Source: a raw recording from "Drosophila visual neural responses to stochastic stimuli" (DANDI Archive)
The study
The authors change ion channel expression in single neuron types of the fly's motion-detection circuit and ask how the timing of the inputs to the direction-selective T4 and T5 cells relates to speed tuning. Mi4 is an inhibitory medulla input to T4.

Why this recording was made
It is one of many two-photon recordings of Mi4 neurons in control and manipulated flies shown visual stimuli. This female fly carries RNAi against the calcium channel cacophony in Mi4. The optic lobe is imaged in the living fly; Mi4 neurons express GCaMP6f (brighter when calcium rises). One grey fluorescence panel; no structures are labelled. The clip covers 0 to 59.69 s: 195 frames, each an average of 4 raw frames (about 0.31 s apart, using the stated 13 Hz; the series header says 3 Hz, taken to be an error), so faster changes are blurred. It is an excerpt (raw frames 9051-9830 of 11577), and what was shown to the fly during it is not stored. Frames appear already motion-corrected, which can leave black margins and jumps; bleaching is not corrected. Contrast is fixed, with 1 px smoothing. Stripes or uniform flicker are probably stray stimulus light. Scale not recorded; the picture may be rotated or mirrored.

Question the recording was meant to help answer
How does calcium in Mi4 neurons vary over time during visual stimulation when cacophony is targeted by RNAi?

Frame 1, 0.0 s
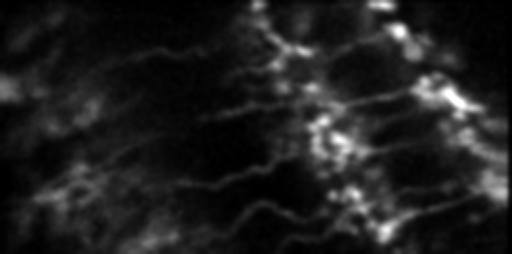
Mi4 neurons repeat column by column across the medulla, each sending a thin neurite across its depth and forming synaptic arbors in particular layers. Here two bands of knobbly varicosities are joined by fine neurites, and other neurites run from the middle band toward a third, hazier zone. These are probably layer-specific arbors; the hazy zone may lie partly out of focus, and without labels I cannot say which side faces the retina.

In other work, Mi4 responds to brightening with slow, sustained, graded depolarisation and releases GABA onto T4 dendrites in layer M10, helping T4 to prefer one direction of motion. Depolarisation opens voltage-gated calcium channels, and the calcium that enters drives transmitter release and brightens GCaMP6f. Cacophony is the pore-forming subunit of a main presynaptic channel of this kind, so its knockdown should alter calcium entry and perhaps response timing. How much channel remains is unknown, and other channels could still carry calcium.

At this moment the varicosities are brightest and the neurites faint but continuous. Terminals hold more membrane and indicator per pixel, so this alone does not prove higher calcium there. Uneven brightness between columns could reflect activity, expression or focus. The excerpt starts mid-recording, so this is a reference state, not necessarily rest.

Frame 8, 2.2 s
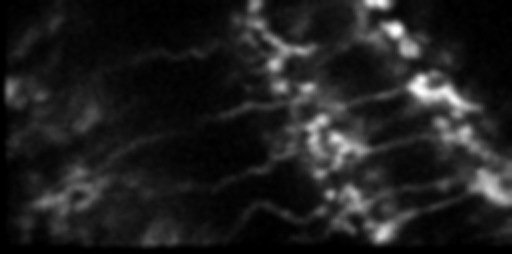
Mi4 calcium shows no clear response over these two seconds. Until about 1.8 s, the varicosities and neurites hold nearly the same pattern, with only small frame-to-frame flicker, so the terminals appear to stay near a steady calcium level. Fast transients could be lost in the averaging.

The change at 2.2 s is more likely the brain moving than the neurons responding. The whole tissue shifts abruptly, and neighbouring parts of the same arbor change in opposite directions: in the brightest arbor of the band farthest from the hazy zone, one end brightens while the other dims. Several thin neurites become more continuous at once, while some of the haze fades. A slightly different depth of the medulla has probably come into focus, perhaps because the fly moved; a calcium change mixed in cannot be excluded.

The new plane also shows a neurite running more clearly into the ring-like arbor of the hazy zone, supporting the idea that this zone is another Mi4 arbor layer.

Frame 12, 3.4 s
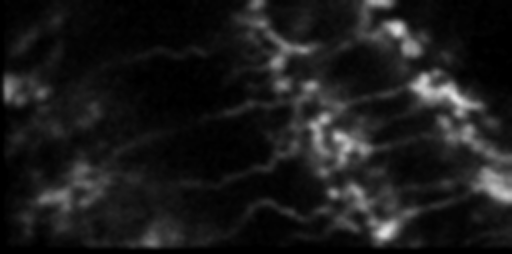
Mi4 terminals dim together at 3.4 s, which could be a small shared fall in calcium, but it happens while the brain is still moving back after its shift at 2.2 s. Until 3.1 s the brightest arbor, in the band farthest from the hazy zone, only dims and recovers between frames, so its calcium shows no lasting rise or fall.

At 3.4 s the loss is wide: both ends of that arbor, the chain beside it, the large terminal near the lowest neurites, the middle-band varicosities and the neurite entering the brightest arbor all lose roughly 10-25% within one sampled step. In the hazy zone the ring-like arbor loses less and keeps its central gap. Terminals in several columns and two layers falling at once is what a shared hyperpolarisation would give. The tissue is also returning toward its earlier position, however, and the end of the brightest arbor that gained most when the brain moved loses more than its core. A change of depth could therefore explain much of the loss, and it cannot be credited to the stimulus or the cacophony knockdown.

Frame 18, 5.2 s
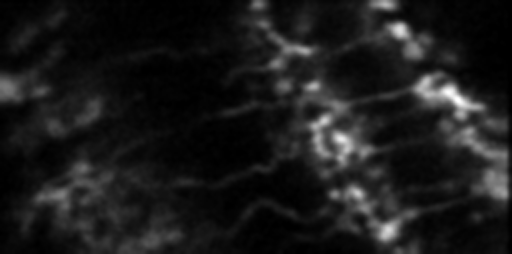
Mi4 terminals in both sharp bands dim together and then mostly recover, the first clear shared fall in GCaMP6f signal here. Between 3.7 and about 4.6 s the brightest arbor, the chain beside it and the middle-band varicosities lose about 15-25%, and most regain the loss by 5.2 s. A brief fall in calcium across columns and layers would do this. The large terminal near the lowest neurites is an exception: it keeps fading to 5.2 s, probably partly because the tissue is still settling after the earlier brain movement.

At 5.2 s a curved arbor in the hazy zone, with diffuse signal near it, brightens by about half or more in one sampled step. That arbor was already faintly visible in the same place, and the ring-like arbor beside it holds its signal and outline. Calcium could therefore have risen in some Mi4 arbors and not in their neighbour. A small change of depth could also favour one branch over another, so a visual response remains unproven.

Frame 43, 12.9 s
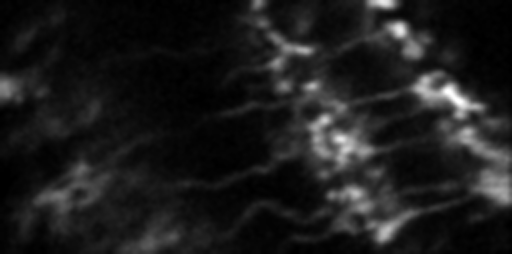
Mi4 signal rises, falls and recovers across both sharp bands in these seconds. Terminals are bright at 5.5-6.2 s, about 20-25% weaker by 7.4-8.3 s, briefly brighter at 8.6 s, and back near their usual level from 9.5 s. The varicosity where the lowest connecting neurite enters loses about half its signal and then regains most of it, while the brightest arbor's core changes less. A slow shared fall in calcium, stronger in some columns than others, fits this well; whether light, internal state or movement drives it cannot be read here.

In the hazy zone, the curved arbor brightens further and then loses about half its signal by 7.4 s, along with the diffuse haze. The ring-like arbor stays within about 10% of its level throughout. It stands out by 12.9 s mainly because its surroundings have dimmed, so the same branches probably remain in the plane.

The large terminal near the lowest neurites gains about half again from 9.2 to 12.9 s. The registration margin beside it closes over the same seconds, so movement could have helped.

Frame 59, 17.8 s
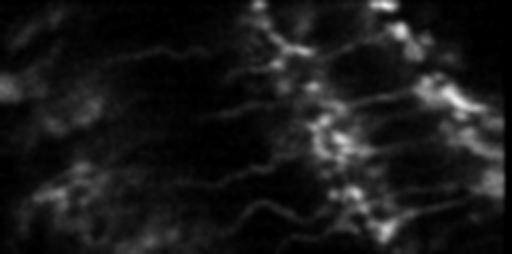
Mi4 terminals first change with a brain movement, then fall and recover together. The large terminal near the lowest neurites is brightest at 13.8-14.5 s and the near end of the brightest arbor, where its neurite enters, follows the same course, while that arbor's core barely changes. A registration margin is open over the same second, and the same pair of structures brightened when the brain shifted at 2.2 s. Movement is therefore the likelier cause of that gain than a local calcium rise.

By 15.4 s both sharp bands have weakened: the lower middle-band varicosities lose about a quarter and the compact middle-band arbor somewhat less. They recover from 15.7 s and then weaken again by about 10-15% at 17.8 s. This is shared across layers, so a calcium contribution is possible.

From 15.7 to 17.5 s arbors in the hazy zone brighten strongly, the one above the ring about doubling, while the ring keeps its signal and outline. Some Mi4 arbors may be more active than their neighbour, though the tissue shifts over the same interval and could tilt them into better focus.

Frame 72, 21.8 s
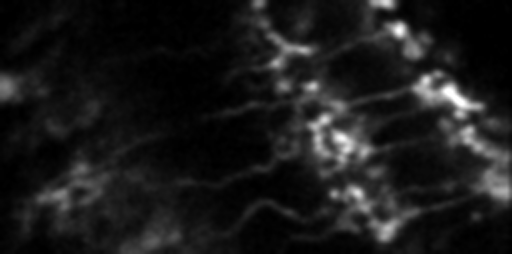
Mi4 terminals in both sharp bands fall to a low near 18.8-19.1 s and then climb back together, reaching a higher level by 21.8 s. From the low, the brightest arbor's core, the compact middle-band arbor and the lower middle-band varicosities each gain about a third, and the large terminal near the lowest neurites nearly half. This is the second marked shared low after the one near 8 s. Slow, graded changes in Mi4 calcium could produce a fall and recovery of this pace.

The recovery starts by 19.4 s, before the registration margin closes at about 20-20.6 s, so the tissue's return to position does not start it. The terminals also keep their shape and fine contrast at the low, where defocus should have blurred them. In the hazy zone the ring-like arbor stays within about 10% of its signal while the arbor above it loses about half between 17.8 and 18.8 s, so the ring and its oblique neurite look clearer mainly because their surroundings dim. A calcium rise is more plausible here than in the earlier flicker, but without stimulus timing it cannot be tied to vision or to cacophony knockdown.

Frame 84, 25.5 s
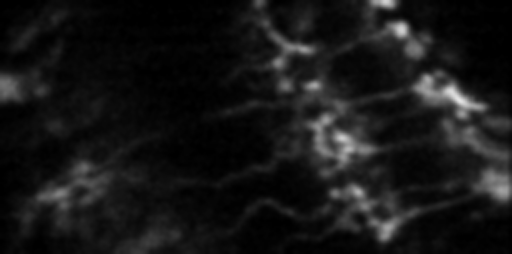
Mi4 calcium seems to hold a raised level and then begin another shared fall. Most terminals keep the brightness gained by about 20-22 s until 24.9 s. They then weaken over two sampled frames: by 25.5 s the brightest arbor, the large terminal and the middle-band varicosities have lost about 12-18%. The fall spans both sharp bands and several columns, and the neurite entering the brightest arbor dims too, so a shared fall in calcium is possible; slight defocus could add to it.

The chain of varicosities beside the brightest arbor starts earlier, easing down from 23.4 s and losing its beaded outline by 25.5 s, while a faint branch beside it becomes easier to see. Calcium falling in one neuron but not its neighbour would do this, as would a small tilt. In the hazy zone the ring-like arbor keeps its signal and outline while the arbor above it keeps fading. The ring's stability argues against a large change of depth.

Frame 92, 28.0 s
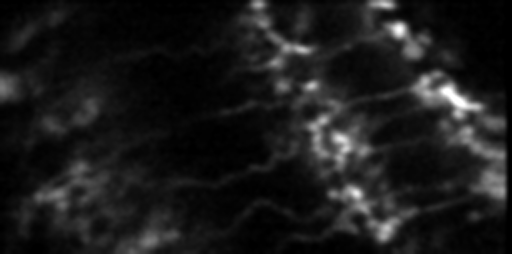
Mi4 terminals reach another shared low and then rise together within about 0.6 s. From 25.8 to 27.4 s both sharp bands keep weakening: the chain beside the brightest arbor and the near end of that arbor fall to about two-thirds of their usual signal, and the compact middle-band arbor to under three-quarters, while the brightest arbor's core falls less. By 28.0 s the lower middle-band varicosities and the near end of the brightest arbor have gained nearly half, the chain about a third and the core about a fifth. Shared lows also came near 8 and 19 s, so slow falls and recoveries are now a repeated feature of these neurons.

Depolarisation reaching many Mi4 columns could cause the rise. In the hazy zone, arbors beside the ring brighten at the same step, one of them by about 70%. They were already faintly in place, and the ring keeps its signal, so no clear exchange of branches is seen. The tissue also shifts at 26.8-28.0 s, so a change of depth may contribute. Neither vision nor the knockdown can be assigned as the cause.

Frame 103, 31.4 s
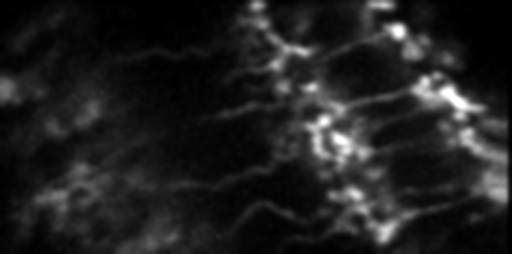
Mi4 signal climbs in both sharp bands over these three seconds, continuing the recovery from the low near 27 s. With a brief pause around 29.8 s, the compact middle-band arbor, the chain beside the brightest arbor and that arbor's near end each gain about 25-30% by 31.4 s. The lower middle-band varicosities and the large terminal gain about 15-20%, and the brightest arbor's core, already bright, only a little. A rise spread over seconds and shared by columns and layers suits slow, graded Mi4 depolarisation, although stimulus timing is missing.

The neurite entering the brightest arbor gains more than the terminals in proportion, by over half. Calcium could rise along the neurite as depolarisation spreads, or nearby unfocused branches could be adding signal. In the hazy zone the arbor above the ring dims and then becomes brightest at 31.4 s, and the ring is at most slightly brighter. The registration margin narrows near 30 s, before the final gain, so movement does not account for all of it.

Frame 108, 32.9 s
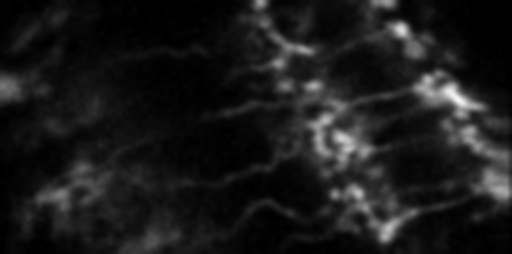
Mi4 terminals fluctuate briefly on top of the raised level reached at 31.4 s. Varicosities in both sharp bands dim together by 32.0 s, recover by 32.3-32.6 s and dim again at 32.9 s. The brightest arbor's core, the bright middle-band arbor and a terminal of the neighbouring column all take part, losing roughly 10-20% from the 31.4 s level by the last frame.

GCaMP6f could follow small calcium changes this quick, and the neurite entering the brightest arbor stays clear at 32.0 s while its terminal dims, which leaves room for calcium changing mainly in terminals. At 32.9 s, however, the neurite weakens with them. Slight movement in depth could still affect thick and thin branches unequally.

In the hazy zone, the arbor above the ring and the haze around it fade, so the oblique neurite to the ring-like arbor stands out more by 32.6-32.9 s although it is not itself brighter. The ring persists, so any shift is small. Neither a visual response nor a knockdown effect can be assigned.

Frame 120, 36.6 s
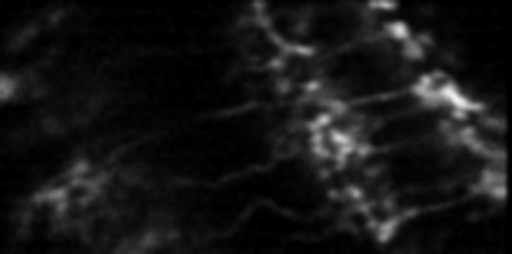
Mi4 signal declines slowly across both sharp bands, unequally between columns. From 33.2 to 36.6 s the lower middle-band varicosities and the chain beside the brightest arbor lose about a third, the large terminal and the compact middle-band arbor about a fifth, and the brightest arbor's core holds until 36.3 s and then dips. The thin neurites running toward the hazy zone fade too, one of them almost disappearing.

A decline spread over three seconds fits slow, graded Mi4 signalling, and similar shared falls led to the lows near 19 and 27 s. Mi4 neurons serve separate columns, so calcium could fall further in some than in others. The arbors stay in place with the same outlines, and the ring-like arbor in the hazy zone loses only about a tenth, so a large change of depth is unlikely. A slight tilt could still add to the fading of the chain, which loses its beaded outline. Without stimulus timing the decline cannot be assigned to vision or knockdown.

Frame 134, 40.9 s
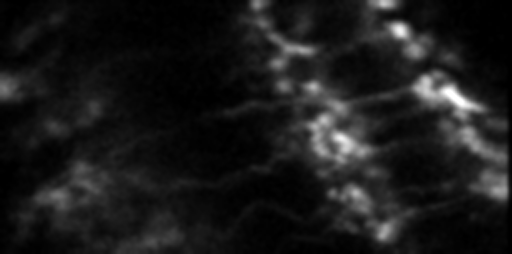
Mi4 terminals reach their deepest shared low and then recover strongly. By 38.2-39.4 s the lower middle-band varicosities, including the one where the lowest connecting neurite enters, are at about half their usual signal, and the chain beside the brightest arbor and the large terminal at about 60%. The compact middle-band arbor loses about a fifth, and the brightest arbor's core only about a tenth. From 39.7 s all of them climb, with a brief setback at 40.6 s. By 40.9 s the chain and lower middle-band varicosities have gained over three-quarters and the compact arbor about 40%.

The ring-like arbor keeps its outline through most of the recovery and softens slightly only at the last step. Terminals hold their shape and fine contrast at the low, where defocus should have blurred them. A shared fall and rise of calcium, larger in some columns, is therefore probably a main part of this. Earlier lows came near 8, 19 and 27 s, so the pattern now repeats roughly every ten seconds, as a repeating stimulus or a rhythmic internal state might produce. Small movements may still contribute.

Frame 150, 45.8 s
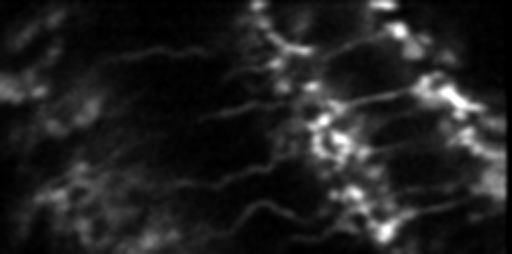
Mi4 signal stays raised for more than four seconds in both sharp bands after the low near 39 s. By 41.5 s most terminals are 10-20% above their usual level, and the lower middle-band varicosities have about twice the signal they had at the low. The neurites joining the bands, the lowest wavy neurite and a long one toward the hazy zone gain as well. Brief shared dips at 42.2, 43.4 and 45.2 s each recover. A maintained rise like this would suit the sustained response of Mi4 to brightening known from other work, although no light record confirms it.

At 45.8 s the middle band and the chain beside the brightest arbor brighten further, while the large terminal near the lowest neurites does not. Arbors of the hazy zone, above and below the ring, gain most. The ring stays in view with little change in signal. A registration margin opens at this step, so a small movement probably contributes to the last gain; the earlier plateau began without one.

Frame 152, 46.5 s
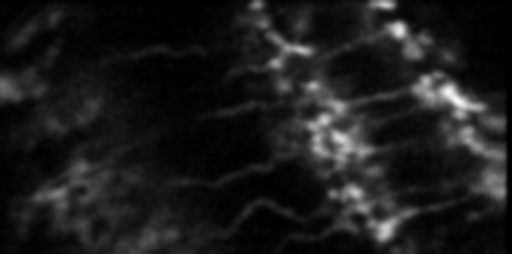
Mi4 terminals dim together at 46.5 s, which could be a brief shared fall in calcium, but a further change of depth explains more of what happens. The signal does not fall everywhere at once. At 46.2 s arbors in the hazy zone and several thin neurites weaken, while the brightest arbor's core and the middle-band varicosities stay bright. One step later those varicosities dim, and the compact middle-band arbor breaks into smaller spots.

At that same step a faint neurite beside the one entering the brightest arbor becomes clearer, and the wavy neurite and short branch among the lowest neurites sharpen again. Falling calcium alone would not bring thin branches into view as terminals fade. The middle-band brightening at 45.8 s has therefore mostly been lost within a second, which supports reading it as a passing depth change or small fluctuation rather than a sustained response.

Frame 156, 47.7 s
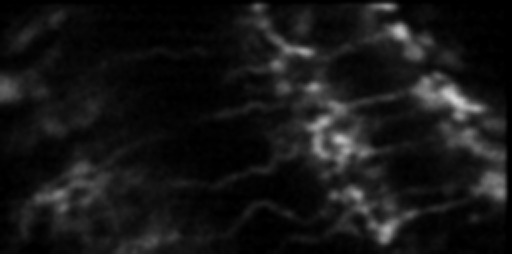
Mi4 terminals recover briefly and then fall together, starting another shared decline. The middle-band core brightens at 46.8 s and the brightest arbor is strong through 47.4 s, so the dimming at 46.5 s was short-lived. Many terminals then weaken step by step from 47.1 s. By 47.7 s the brightest arbor, the compact middle-band arbor, the chain beside the brightest arbor and the lower middle-band varicosities have lost about 20-30%, and the large terminal nearest the registration margin about 12%. The neurite entering the brightest arbor stays continuous but loses about a quarter as well.

A shared fall in calcium would fit a decline that crosses columns and layers and includes neurites. In the hazy zone the arbor above the ring fades over the same second, so the oblique neurite leading into the ring stands out again, while the ring itself loses under a tenth. A small change of depth could add to the fading of the chain, which softens. The stable ring and unchanged outlines of the other arbors make it a less complete explanation.

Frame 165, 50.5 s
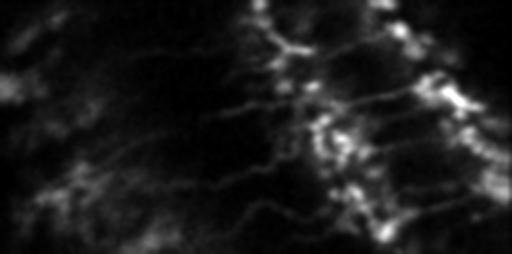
Mi4 terminals sit in another shared low and then rise abruptly together. From 48 to 49.8 s the lower middle-band varicosities are at about 60-70% of their usual signal, the chain beside the brightest arbor and the large terminal at about 70%, the compact middle-band arbor at about 80%, and the brightest arbor's core only slightly down. Within about 0.6 s, by 50.5 s, the lower middle band nearly doubles, the chain and large terminal gain about two-thirds or more, the compact arbor 40% and the core about a fifth. Connecting neurites recover too.

That breadth across columns and layers is what a shared depolarisation would give. This low follows those near 8, 19, 27 and 39 s, so the cycle of roughly ten seconds continues. The registration margin closes as the signal rises, so movement may help to shape the step. The arbors keep their outlines, though, and were not blurred at the low, so refocusing alone is a weaker explanation than calcium plus some movement. Stimulus timing would be needed to tie it to vision.

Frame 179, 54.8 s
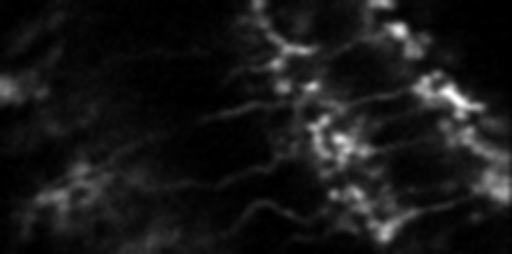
Mi4 signal eases down from the high reached at 50.5 s. Terminals in both sharp bands step down by 52.0 s and then fluctuate near their usual level until about 54.2 s. By 54.8 s the chain beside the brightest arbor and the lower middle-band varicosities are about 20-25% below the high, and the large terminal and compact middle-band arbor about 10-15%. The brightest arbor's core dips at 52.0 s, recovers by 52.6 s, dips at 52.9 s, is bright again at 54.2 s and then loses about a tenth. Small shared calcium fluctuations on a slow decline would fit.

In the hazy zone the arbor above the ring brightens until 51.4 s and then loses over half its signal by 54.8 s, with the haze around it. The ring-like arbor hardly changes and regains a clear outline against the darker surroundings. Its stability, and the unchanged pattern of the terminals, argue against a marked change of depth, although the tissue could still be tilting slightly. Neither vision nor knockdown can be assigned.

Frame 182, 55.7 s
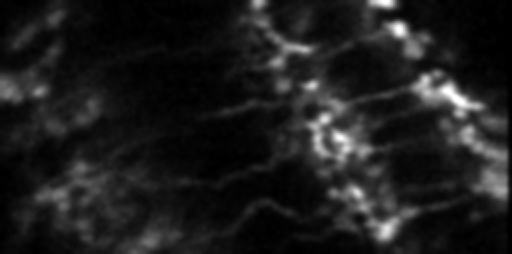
Mi4 terminals rise modestly together by 55.7 s, with the hazy zone leading. By 55.4 s the arbors above and below the ring are already brighter, while the terminals have barely moved. One step later the compact middle-band arbor, the lower middle-band varicosities and the chain beside the brightest arbor have gained about 12-16%, and the varicosity where the lowest connecting neurite enters about a fifth. The brightest arbor gains less and the large terminal almost nothing. The neurite entering the brightest arbor also becomes clearer.

Calcium could be rising in many columns with different strength. The hazy zone gains most, its arbors brightening by about 45-80% while the ring stays in view with little change. Much the same combination appeared at 45.8 s, about ten seconds earlier, and each time a registration margin opened. A repeated brain movement therefore probably contributes, but a stimulus that both excites Mi4 and makes the fly move would do the same. The frames cannot separate these, or assign the gain to vision or cacophony knockdown.

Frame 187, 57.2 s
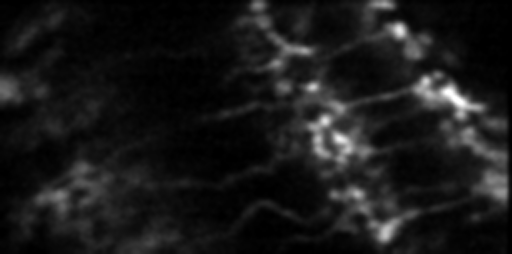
Mi4 signal eases down across both sharp bands. Between 56.0 and 57.2 s the lower middle-band varicosities and the chain beside the brightest arbor lose about a fifth, and the compact middle-band arbor, the large terminal and the brightest arbor's core about a tenth. The neurite entering the brightest arbor holds most of its signal. The loss is unequal but shared, and most of the gain made at 55.7 s has gone.

A gradual decline over about a second suits slow, graded Mi4 signalling, and shared declines of this kind preceded the earlier lows. The hazy zone fades most: the arbor above the ring loses over 40% step by step, while the one below it fades less. The ring-like arbor keeps its signal within a few percent. Slow drift in depth cannot be excluded, but arbors dimming in place beside a steady neighbour fit a fall of calcium in some cells at least as well.

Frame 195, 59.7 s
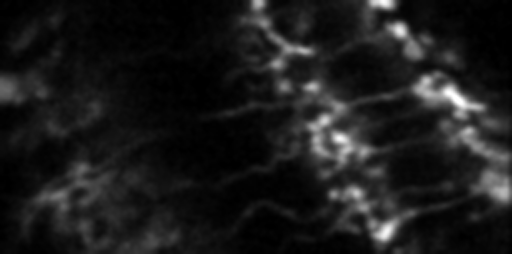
Mi4 terminals fall to a further shared low and rise together at the end. By 58.2-58.8 s the chain beside the brightest arbor and the lower middle-band varicosities are at about 70% of their usual signal, the large terminal at about 80% and the compact middle-band arbor about 85%. They climb from 59.1 s and are brightest at 59.7 s: the chain and lower middle band gain nearly half, the large terminal a third, the compact arbor about a quarter and the brightest arbor's core about a sixth. The varicosity where the lowest connecting neurite enters nearly doubles.

Lows near 19, 27, 39 and 49 s came at similar spacing, so this is probably the next turn of a rhythm of roughly ten seconds. The registration margin has closed by 58.8 s, before the main gain, and the arbors keep their outlines, so better focus does not readily explain all of it. A shared rise in calcium is likely to contribute. The excerpt ends before showing whether it lasts, and it cannot be tied to vision or cacophony knockdown.

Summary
Mi4 neurons repeat across medulla columns, with varicose arbors in layers joined by thin neurites. In other work, Mi4 is a one-column GABA neuron contacting the base of T4 dendrites [PMC5435463], and brightening depolarises it in a slow, graded way. Cacophony is the channel behind evoked release at fly synapses [PMC9352347], so its knockdown should reduce calcium entry at terminals.

Here GCaMP6f rises and falls together across columns and both sharp bands, with a spacing of roughly ten seconds. Shared lows come near 8, 19, 27, 39, 49 and 58.5 s, with recovery between them. The size differs between arbors: at 39 s the lower middle-band varicosities fall to about half their usual signal, the chain beside the brightest arbor to about 60%, and the brightest arbor's core only by about a tenth. Most arbors keep their outlines and are not blurred at the lows, and the ring-like arbor of the hazy zone stays within about 10% of its level in most cycles while its neighbours brighten and fade. The clearest change of depth is the brain shift at 2.2 s; later shifts are smaller.

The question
The movie answers this partly. With cacophony RNAi present, Mi4 signal still varies in a slow, repeated, shared way, probably including real calcium changes. The 39 to 42 s and 49 to 50.5 s recoveries show it best; 2.2 s shows what movement looks like. In recordings of other flies, another knockdown fly at the same point of its session rises and falls in step with this one, and one control fly has lows at much the same spacing; three more flies show it weakly or not at all. A repeating stimulus is therefore the likely pacemaker, but its times are not stored. The movie cannot say what the RNAi changes: knockdown strength is unknown, response sizes cannot be compared fairly between these clips, and averaging to 0.31 s hides small timing differences. The brain also shifts sideways at a similar rhythm, so some of the signal change may come from movement.

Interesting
1. The rhythm of about ten seconds appears in different flies, with and without the RNAi. A repeating light stimulus would explain this best; movement paced by the same stimulus is the alternative. I am fairly confident of the rhythm and moderately confident that calcium contributes. Logging the stimulus and co-expressing a calcium-insensitive red marker would test it.

2. The brain shifts sideways at a similar spacing, often near the moments when hazy-zone arbors brighten. Flies have muscles that move the retina and smoothly track visual motion [PMC10103069]; these or body movements might tug the optic lobe. I have low confidence in the cause. Filming the retina and body while imaging volumes would test it.

3. Neighbouring arbors differ: some halve their signal while the brightest arbor's core and the ring barely change. Columns may see different parts of the stimulus, or remaining channels may differ between cells; indicator level, unfocused light and slight tilt are alternatives. My confidence is low. Mapping each column's receptive field with and without the RNAi, plus tagged cacophony, would test it.

